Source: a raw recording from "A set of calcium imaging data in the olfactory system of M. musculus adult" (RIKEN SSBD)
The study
In vivo two-photon GCaMP imaging of the adult mouse olfactory system (sensory neurons, their axon terminals, and mitral/tufted cells), comparing activity during nasal airflow and during odors at several dilutions.

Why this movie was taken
It is one trial of a concentration series that also has guaiacol dilutions and blanks. A living, tracheotomized mouse receives artificial sniffing, one cycle per 0.6 s (inferred). GCaMP3 reports calcium in olfactory bulb mitral/tufted cells, probably their dendrites in glomeruli (inferred). The odor, acetophenone 1:100, is read from the file label. Stimulus times are not recorded; onset at about 55 s is inferred from sampled trials of the series, and the offset is unknown. Both panels show the same 477 x 24 µm strip. Top: gray fluorescence, fixed contrast, lightly smoothed. Bottom: dF/F against the mean of 48-53 s, 4 µm blur: black no change, red +30%, yellow +80%, white +150% or more, blue -25%, cyan -50%. The 211 frames, 0.104 s apart, each average 3 scans and cover 48.0-69.9 s of a 73 s recording. The detector offset is not subtracted, and motion and bleaching are not corrected. The strip is narrow, so structures may be cut off.

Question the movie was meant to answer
Does mitral/tufted calcium change in this strip during the odor trial, and if so, where, when and in which direction?

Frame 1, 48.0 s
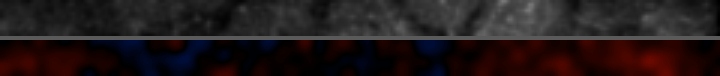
Mitral and tufted cells are the output neurons of the olfactory bulb. Each sends a primary dendrite into a glomerulus, where the axons of sensory neurons expressing one odorant receptor converge and release glutamate. Periglomerular and short-axon cells shape that input locally, granule cells inhibit the lateral dendrites deeper down, and inhibition can push some output cells below their resting activity. GCaMP3 reports the calcium that enters these cells with spikes and synaptic drive, smoothed over hundreds of milliseconds. The tracheotomy separates breathing from nasal airflow, so artificial sniffs deliver air, and later acetophenone, at a fixed rhythm. In other work, airflow alone can drive the bulb, because some sensory neurons respond to mechanical pressure.

The cells are now in their pre-odor state, about 7 s before the inferred onset. Labelled neuropil forms brighter patches, probably dendritic tufts in neighbouring glomeruli, separated by dim gaps that could be vessels or glomerular borders. Calcium lies close to its baseline mean: mildly above it in several patches, most clearly toward one end of the strip, and slightly below it in others, including the close-up region. This patchwork may reflect sniff-coupled or spontaneous activity, but one frame cannot separate that from noise, motion or slow drift.

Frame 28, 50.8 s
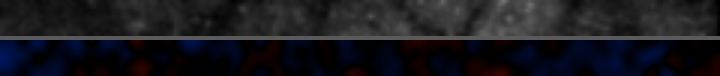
The mitral and tufted cells are at rest but not silent: several glomeruli already follow the artificial sniffs. Calcium in the neuropil near the end of the strip that was raised at 48.0 s falls back within about 0.3 s, then rises again near 48.6, 49.2, 49.8 and 50.4 s, once per 0.6 s sniff cycle. The brightest patch and the dim neuropil at the opposite end rise on the same beats. Each pulse is small, at most about 5-10% averaged over a patch, and none builds up.

No odor is expected yet, so airflow itself probably drives these pulses; in other work air movement excites some sensory neurons mechanically [PMC7378796]. The late-starting type of patch in mid-strip and the structures between the dim gaps show little or none of the rhythm, so it is specific to some glomeruli rather than a shared brightness change, and the tissue hardly shifts sideways. A small focus movement with each sniff remains possible. These pulses set the resting range that an odor response must exceed and outlast, in either direction.

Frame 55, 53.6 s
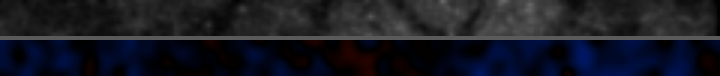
The mitral and tufted cells keep their sniff-timed resting rhythm, with no build-up in any glomerulus. Shared weak rises come near 51.0, 51.5, 52.2, 52.8 and 53.4 s, one per 0.6 s cycle, each followed by a dip slightly below baseline such as those at 53.2 and 53.6 s. The rises are at most about 5-8% averaged over a patch. They differ in which glomerulus leads: the dimmer patch is strongest at 51.5-51.6 s, the mid-strip patch at 52.2-52.4 s and again at 52.8 s.

The fixed period makes airflow-driven input the likeliest source, with spontaneous bursts, perhaps spread by external tufted cells, adding the uneven strength from cycle to cycle. The rhythm is absent from some labelled patches, which argues against a shared brightness change, although slight focus movement at each sniff is not excluded. What looks like a slow wave when only some moments are compared is this faster rhythm. No glomerulus holds its rise, so this is not an odor response.

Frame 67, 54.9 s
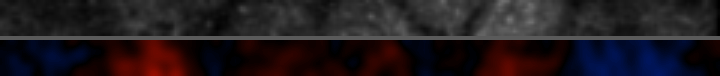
The mitral and tufted cells may be starting to separate into glomerulus-specific responses, at about the inferred odor onset, but one moment cannot establish this. Two more resting pulses, at 54.0 and 54.6-54.7 s, were shared by several glomeruli, including the dimmer and brightest patches, and faded. At 54.9 s the sniff rhythm should be in its trough, and the neuropil beyond the brightest patch is indeed about 6% below baseline. Yet calcium is up by about 10% across the dimmer patch, with spots near +15%, and by about 5% in the brightest patch, with spots near +10%; it is barely raised mid-strip.

This off-beat rise is hard to explain by airflow drive continuing as before. If it persists, it would fit acetophenone beginning to drive some receptor channels while others are untouched. Noise and slight movement remain possible, because each change is still close to the resting range.

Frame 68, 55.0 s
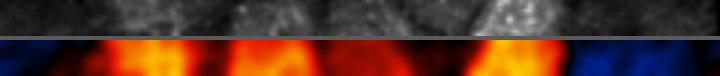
Mitral and tufted cells of several glomeruli now fire strongly and nearly together, the first activity clearly beyond the resting range. Within about 0.1 s, calcium climbs to roughly +70% in the dimmer patch and the brightest patch, which were already rising at 54.9 s. It reaches about +50-60% in the patch between them, which had been near baseline, and only about +20-30% in the mid-strip patch. The rises follow the neuropil patches and largely spare the gaps, so dendritic calcium explains them better than movement or a shared drift.

This supports the earlier suspicion of odor onset: acetophenone probably arrived with a sniff and drove several receptor channels at once, as a concentrated odor can. The later start in the third patch could reflect weaker receptor binding or slower recruitment within its glomerulus. The neuropil beyond the brightest patch stays slightly below baseline, but no further than at rest, so inhibition there is unproven.

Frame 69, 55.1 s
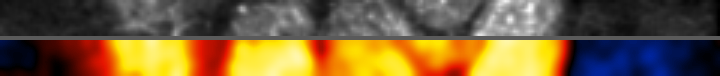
Acetophenone, as the likely stimulus, now drives nearly every well-labelled glomerulus in the strip, and the mitral and tufted response is still growing steeply. Within about 0.1 s, dendritic calcium reaches roughly +105% in the brightest patch and in the patch that started late, about +95% in the dimmer patch and about +75% mid-strip. A small patch between the mid-strip and brightest ones, near baseline a moment ago, jumps to about +70%. Dim gaps set it apart, so it is probably another glomerulus recruited about one frame later.

The late patch has caught up with the early ones, so a later start does not mean a weaker response here. Receptor affinity could set the delay, with external tufted cells then amplifying the input, but GCaMP3's slow, nonlinear rise could exaggerate such small differences. The dim neuropil beyond the brightest patch averages about -10%, slightly lower than any of its resting troughs. It is not recruited, and active inhibition is possible but unproven.

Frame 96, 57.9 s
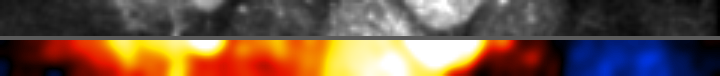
Acetophenone's nearly shared onset now breaks into different time courses, as each glomerulus's mitral and tufted cells shape their own response while still pulsing with the sniffs. The dimmer and late-starting patches reach about +150% by 55.5 s. The brightest patch peaks just below that at 55.7 s, then falls through weaker pulses at 56.2 and 56.7 s to about +10% by 57.9 s. The late-starting patch falls from about 56.8 s to +40%, the dimmer patch to about +70%. The mid-strip patch pulses once per sniff above about +125%, and the small patch beside it stays above +150%. A patch at the strip's edge builds more slowly, reaching +150% only by about 55.9 s.

Because some glomeruli decline while neighbours keep pulsing, odor removal alone is unlikely. Sensory-neuron adaptation or bulbar inhibition probably contributes; in other work bulbar output can adapt while its sensory input stays fairly stable [PMC8474650].

The dim neuropil beyond the brightest patch drops to about -13%, near -20% in places, and stays there without its resting sniff pulses. Losing both level and rhythm strengthens the case for inhibition; in other work stronger excitation goes with stronger suppression in other glomeruli [PMC11908152].

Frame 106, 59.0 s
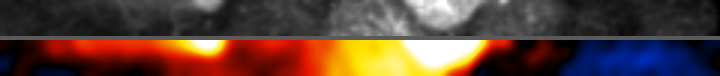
The split between glomeruli widens: the dimmer patch, slow to decline until now, joins those whose mitral and tufted cells are losing drive, while its neighbours stay active. Its calcium falls from about +70% to below +20%, staying higher beside the edge patch. The late-starting patch slips from about +40% to +15-20%. Since GCaMP3 itself takes several hundred milliseconds to decay, firing there may have dropped more abruptly.

The small patch and the edge patch still exceed +150%, and their fluorescence shows no steep loss. The mid-strip patch peaks at 58.0-58.1 s and again, more weakly, near 58.6 s, with lows at 58.4 and 59.0 s. The small patch's fluorescence rises and falls nearly in step, so each sniff is still delivering input to at least two glomeruli.

The neuropil beyond the brightest patch stays near -11 to -13%, without sniff pulses. Persistent odor with channel-specific adaptation or inhibition fits best, although odor removal followed by unequal after-responses is not excluded.

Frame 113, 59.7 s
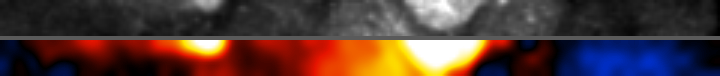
Sniff-timed input still reaches the mid-strip glomerulus, but its mitral and tufted cells now begin to lose drive. Their calcium dips to about +75% at 59.0 s, rises to about +100% at 59.2-59.3 s, then falls to roughly +58% by 59.7 s, below its recent lows. This peak follows the last by about 0.6 s, as the sniff cycle predicts. The dimmer patch shows only a faint dip and recovery, close to noise, then slips to about +10%.

The small and edge patches remain above +150%, and the small patch's fluorescence still pulses at about full size with this sniff. Loss of drive mid-strip is therefore specific to that channel, as adaptation or local inhibition would make it, rather than a shared fall in odor supply.

The brightest patch stays near baseline, and the neuropil beyond it holds at about -12 to -14% through the peak and fall. That steadiness suggests tonic inhibition rather than suppression renewed at each sniff, but a lasting focus shift could look similar.

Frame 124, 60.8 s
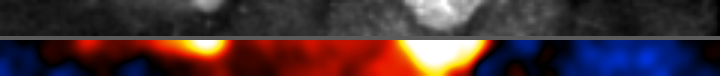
The mid-strip glomerulus's mitral and tufted cells keep rising and falling in time with the sniffs, but each cycle now reaches a lower level. Their calcium recovers to about +70% at 59.8-59.9 s, falls to about +40% by 60.3 s, rises only slightly at 60.4 s, then sinks to roughly +25% by 60.8 s. The last peak is small, but it falls on the same 0.6 s beat as the earlier ones.

The neighbouring small patch still exceeds +150%, and its fluorescence pulses with these sniffs at about the same depth as before. Falling odor delivery would be expected to weaken both, so sensory-neuron adaptation or growing local inhibition in the mid-strip channel is the better explanation, unless its receptors need a higher odor concentration. The edge patch also stays above +145%. The brightest patch drifts to baseline or slightly below.

The neuropil beyond it stays near -11 to -14%, so its suppression does not track mid-strip activity.

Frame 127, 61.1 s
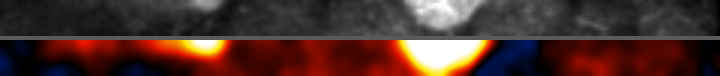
The mitral and tufted dendrites beyond the brightest patch abruptly escape their suppression and overshoot rest, the first sharp reversal there since the odor response began. Their calcium is still about -12% at 60.9 s, slightly above baseline across most of this neuropil at 61.0 s, and about +10%, up to +19% locally, at 61.1 s, as fine processes in it become clearer.

The rise lands on the beat of these dendrites' resting sniff rhythm from before the odor, and the far-end dendrites pulse weakly with it. Renewed airflow drive after inhibition lifts is therefore the likeliest cause, with rebound excitation adding the overshoot. It comes 6.0 s after onset, which suggests that odor delivery is ending; in other work some cells around glomeruli respond to odor offset [PMC3578271]. The blank trial shows a weaker dip and a similar sudden rise here near 61.7 s, so valve switching or residual odor may contribute.

The brightest patch next to it stays at or slightly below baseline, so a shared shift of the strip is unlikely, though local movement remains possible. The small and edge patches still show near-ceiling responses.

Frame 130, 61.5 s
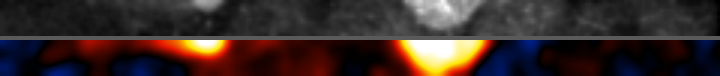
Odor drive now appears to fail in every glomerulus that is still active, while the dendrites beyond the brightest patch come down from their overshoot without falling back into suppression. Those dendrites hold about +7 to +11% until 61.3 s and are near baseline by 61.5 s, as expected of one short sniff-timed pulse whose calcium then clears. Settling near rest still fits released inhibition, but one trough is too short to show that the release lasts.

The small patch's flank facing the brightest patch drops to about +120% by 61.5 s, and its fluorescence increase shrinks by about a quarter within 0.3 s. The edge patch's fluorescence starts to fall too, mid-strip calcium goes from about +13% to +3%, and the weak residual elevations in the dimmer and late-starting patches roughly halve or more. Channels with such different histories falling together point to a shared cause, most simply loss of odor. In the guaiacol trials of this series, sustained responses also begin to fall at about 61-62 s, which supports an odor end near 61 s, although its time is not recorded.

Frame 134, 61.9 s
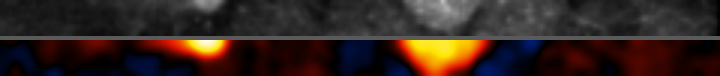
The small glomerulus's mitral and tufted cells now clearly lose their drive, confirming the decline hinted at 61.5 s. Their dendritic calcium falls without pause from at least +135% to roughly +85%, with its baseline fluorescence pattern unchanged. A drop this steep within 0.4 s is close to GCaMP3's own clearance rate, so firing probably fell sharply. The edge patch falls much less, to about +120-130%, so the two longest-lasting channels separate, while the last weak elevations in the dimmer and late-starting patches all but disappear.

Beyond the brightest patch, dendrites near baseline at 61.5-61.6 s rise again to about +8% at 61.8 s. This follows the previous rise by about 0.6 s, one sniff period, which favors resumed airflow-driven activity over a single rebound burst and suggests that inhibition remains lifted, though the change is weak. Because the small patch falls meanwhile, a shared brightness shift is unlikely. Odor that has just ended or is fading would link the falling responses to the lifted suppression, although the offset itself is not recorded.

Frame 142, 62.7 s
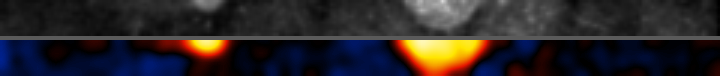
The mitral and tufted dendrites beyond the brightest patch now fire in a third weak burst, which makes sniff-timed airflow drive the likelier explanation there. Their calcium returns to about baseline at 62.0-62.2 s, rises together to roughly +15-20% at 62.3-62.4 s, and is at or just below rest by 62.7 s. Peaks near 61.1, 61.8-61.9 and 62.4 s fit the 0.6 s sniff cycle, and no trough returns to -20 to -25%, so inhibition there seems largely lifted.

The small glomerulus stops declining: its dendrites partly recover by 62.2 s, dip at 62.4 s and reach roughly +100% again by 62.7 s. Its steep fall was therefore a step to weaker, probably still sniff-modulated drive, not the end of firing. It dips while the neuropil beyond the brightest patch peaks, so the two may follow different sniff phases, through input delay or local inhibition, though one cycle cannot show this. The edge patch slips slowly toward +100-120%.

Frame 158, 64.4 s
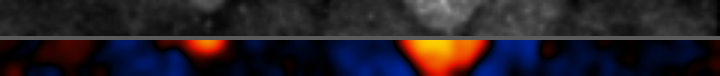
The two longest-lasting glomeruli now wind down in different ways. The edge patch's mitral and tufted cells lose drive steadily, their dendritic calcium sliding from about +105% to roughly +50%, much slower than GCaMP3 clears, so firing is probably tapering rather than stopped. The small glomerulus instead pulses once per sniff: highs of about +100, +90 and +95% at 62.7-62.8, 63.3 and 63.9 s, lows of about +75, +57 and +60% at 63.0-63.1, 63.6 and 64.2 s. By 64.4 s it is rising again. Residual odor or an after-response is therefore still gated by airflow.

Beyond the brightest patch, weak rises of about 5% come at 63.0, 63.5 and 64.2 s, when the small glomerulus is low or nearly so, with dips at its highs. Three opposed cycles make different sniff phases convincing. While strongly driven, the small glomerulus pulsed only slightly ahead of that neuropil's resting beat, so its phase has since shifted by about a third of a cycle.

Dendrites flanking it, including on the brightest patch's side, stay about 5-10% below baseline. The blank trial shows a change of only 1-2% there, so bleaching explains little; a post-response undershoot or lateral inhibition is likelier, with slow drift possible.

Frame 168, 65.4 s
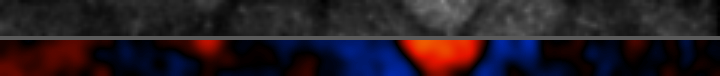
The small glomerulus's mitral and tufted cells still receive sniff-timed drive, but each pulse now adds to a weaker response. Their dendritic calcium peaks at roughly +80% at 64.5 s, falls to about +47% by 64.9 s, recovers only to about +60% at 65.1-65.2 s and reaches +40% by 65.4 s. With the 63.9 s peak, the 0.6 s spacing fits the sniff cycle. The edge patch instead slides almost smoothly from about +50% to +20-25%, so its firing is probably tapering without much sniff modulation.

The neuropil beyond the brightest patch and that at the far end of the strip dip weakly at 64.5 and 65.1 s, when the small glomerulus peaks, and rise at 64.8 and 65.4 s as it falls. This continues the opposed sniff phases and argues against a shared brightness change, though each swing is only about 5% and slight movement could contribute.

Flanking dendrites stay about 5-10% below baseline through both pulses, which fits a slow undershoot better than inhibition renewed at each sniff.

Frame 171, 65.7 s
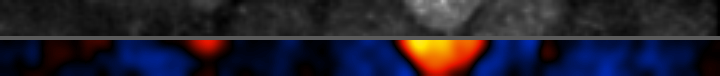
The small glomerulus's mitral and tufted cells fire another clear pulse, slightly stronger than the last one. Their dendritic calcium holds near +40% until 65.5 s, then climbs to roughly +65%, and to about +75% on the side facing the mid-strip patch, by 65.7 s. Coming 0.5-0.6 s after the 65.1-65.2 s peak, it fits the next sniff, and its size suggests that pulse strength varies from sniff to sniff as the average wanes. That side has been the more active one in earlier pulses too, perhaps because dendrites there receive more input, though the strip cuts through the glomerulus.

As it rises, the neuropil beyond the brightest patch falls to about -9%, and the mild elevation at the far end of the strip fades. This again favors opposite sniff phases, through input delay or inhibition, over a shared brightness change. The edge patch stays near +20-25%, with at most a faint matching pulse.

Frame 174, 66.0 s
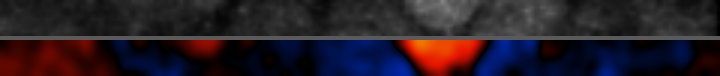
The small glomerulus's mitral and tufted cells finish their pulse while output dendrites at the far end of the strip begin theirs, as expected if one sniff cycle drives them at different phases. In the small glomerulus, calcium falls from about +65% to +42%, fastest on the side facing the mid-strip patch. A loss of roughly a third in 0.3 s is compatible with GCaMP3 clearing after a short burst, so firing need not stop completely.

Far-end dendrites start near baseline and reach about +9%, up to +13% locally, almost throughout by 66.0 s. This comes about 0.6 s after their 65.4 s rise and keeps the beat of their resting rhythm before the odor, which fits airflow-driven input on successive sniffs. The neuropil beyond the brightest patch recovers only to near baseline at 65.9 s, then dips slightly, so it joins weakly at most. Because the suppressed flanks barely change, a shared brightness shift is unlikely; local movement remains possible.

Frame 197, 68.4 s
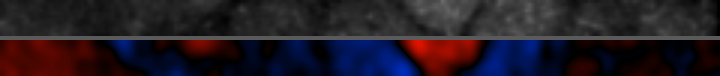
The small glomerulus's mitral and tufted cells still pulse once per sniff while the response beneath wanes, and by the end they reach their weakest level since odor onset. Their dendritic calcium peaks at about +60% at 66.3 s, +56% at 66.9 s, +45% at 67.4 s and +38% at 68.0-68.1 s, with lows of +38, +34 and +26% between, and is about +20% at 68.4 s. The 68.4 s value is another sniff trough on a falling average. A fading after-response or residual odor input would fit.

Far-end dendrites rise at 66.0, 66.5, 67.2, 67.7-67.8 and 68.4 s, by about 8-12%, and return toward baseline whenever the small glomerulus peaks. The neuropil beyond the brightest patch also rises on most of these beats, though only back to about baseline, and falls to about -9% between. Every cycle is resolved here, so opposite sniff phases are well supported. The edge patch levels off near +20-25%, then drifts to about +15%, and the flanks persist at roughly 5-10% below baseline.

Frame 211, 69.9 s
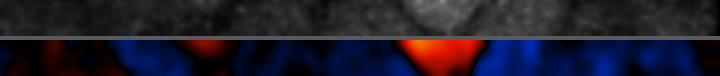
The small glomerulus's mitral and tufted cells still fire in time with the sniff cycle nearly 15 s after the inferred odor onset, so their after-response or residual odor drive has not ended. Their dendritic calcium peaks at about +26% at 68.6 and 69.3-69.4 s, with troughs of about +13% near 69.0 and 69.7 s. The last pulse is the largest, reaching about +35% within 0.2 s, and +45% toward the mid-strip patch, although its decline is not recorded here.

Far-end dendrites do the opposite, raised by about 9-10% at 68.4, 69.0 and 69.6 s and near baseline at 68.7, 69.3 and 69.9 s. The neuropil beyond the brightest patch follows them more weakly. These dendrites keep the same beat as before the odor, so the resting airflow rhythm continues there, and the small glomerulus's pulses run opposite to it. Input delay, local inhibition, or a different mix of mitral and tufted cells, which fire at different respiratory phases [PMC10957668], could set the phase; slight local movement may contribute.

The edge patch holds near +15% and the flanks stay about 5-10% below baseline with little sniff modulation. The blank trial shows only 1-2% loss there, so a slow undershoot fits better than bleaching.

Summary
Mitral and tufted cells read out glomeruli, each collecting sensory axons of one receptor type, while local interneurons shape and suppress their output. From 48.0 to 54.9 s several glomeruli pulsed weakly (about 5-10%) with every 0.6 s sniff, as airflow drive would produce. At 55.0-55.1 s, probably when acetophenone arrived, dendrites in at least five putative glomeruli rose together, to about +70 to +105%, and on to the display ceiling or close to it. An edge glomerulus followed more slowly. The dim neuropil beyond the brightest glomerulus sank to about -13% and lost its sniff rhythm.

The common onset then split. The brightest glomerulus declined from 56 s, the late-starting and dimmer ones by 57-59 s, and the mid-strip one from about 59 s, all while the small glomerulus kept pulsing strongly with each sniff. At 61.0 s the suppressed neuropil was released, and from about 61.3 s all the remaining responses fell together, so odor probably ended near 61 s. Afterwards the edge glomerulus tapered, while the small one still pulsed at +26-35% at 69.3-69.9 s. Channel-specific adaptation or inhibition best explains the early declines, and loss of odor the late one.

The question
Yes: calcium changes in both directions. It rises in several glomeruli at 55.0-55.1 s, far beyond the resting pulses, and follows neuropil patches rather than gaps. Most responses fade over 56-61 s; frames 61.1, 64.4 and 69.9 s show the small glomerulus outlasting the rest. It falls beyond the brightest glomerulus from 55.0 to 60.9 s.

The movie answers where, when and in which direction clearly for the increases. The decrease is small but below every resting trough and sharply bounded, with hardly any sideways shift of the tissue; a local focus change remains possible. Attribution to acetophenone is partial, because stimulus times are unrecorded and this is one trial. The blank trial of this series shows no comparable rise, only a weak one of about 10% in the dimmer glomerulus, but it does show a weaker dip and sudden rise in the same neuropil, so valve switching or residual odor may contribute there.

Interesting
1. Neighbouring glomeruli share an onset but keep very different durations. Receptor affinity, adaptation or local inhibition could set persistence. The difference is certain here; its cause is not. Recorded odor timing, other dilutions, and imaging sensory terminals alongside mitral/tufted dendrites would separate input from bulbar processing.

2. The neuropil beyond the brightest glomerulus loses both calcium and sniff rhythm for 6 s, then resumes its pre-odor beat at 61.0 s. Guaiacol excites the same neuropil in other trials, so acetophenone probably recruits inhibition onto a working channel. I am confident in the change and moderately so in inhibition. Repeats with a structural marker and motion correction, then local GABA receptor block, would test it.

3. During the odor the small glomerulus peaks slightly ahead of the beat that other dendrites follow at rest; after about 61.5 s its pulses shift by about a third of a cycle and run opposite to the far-end dendrites, which keep their pre-odor timing. Odor drive and airflow drive may therefore reach this glomerulus at different phases, or inhibition may reset it. The phase change is clear in this trial; its cause is open. Recording nasal pressure, imaging faster, and changing the sniff period would show whether the phases follow airflow.

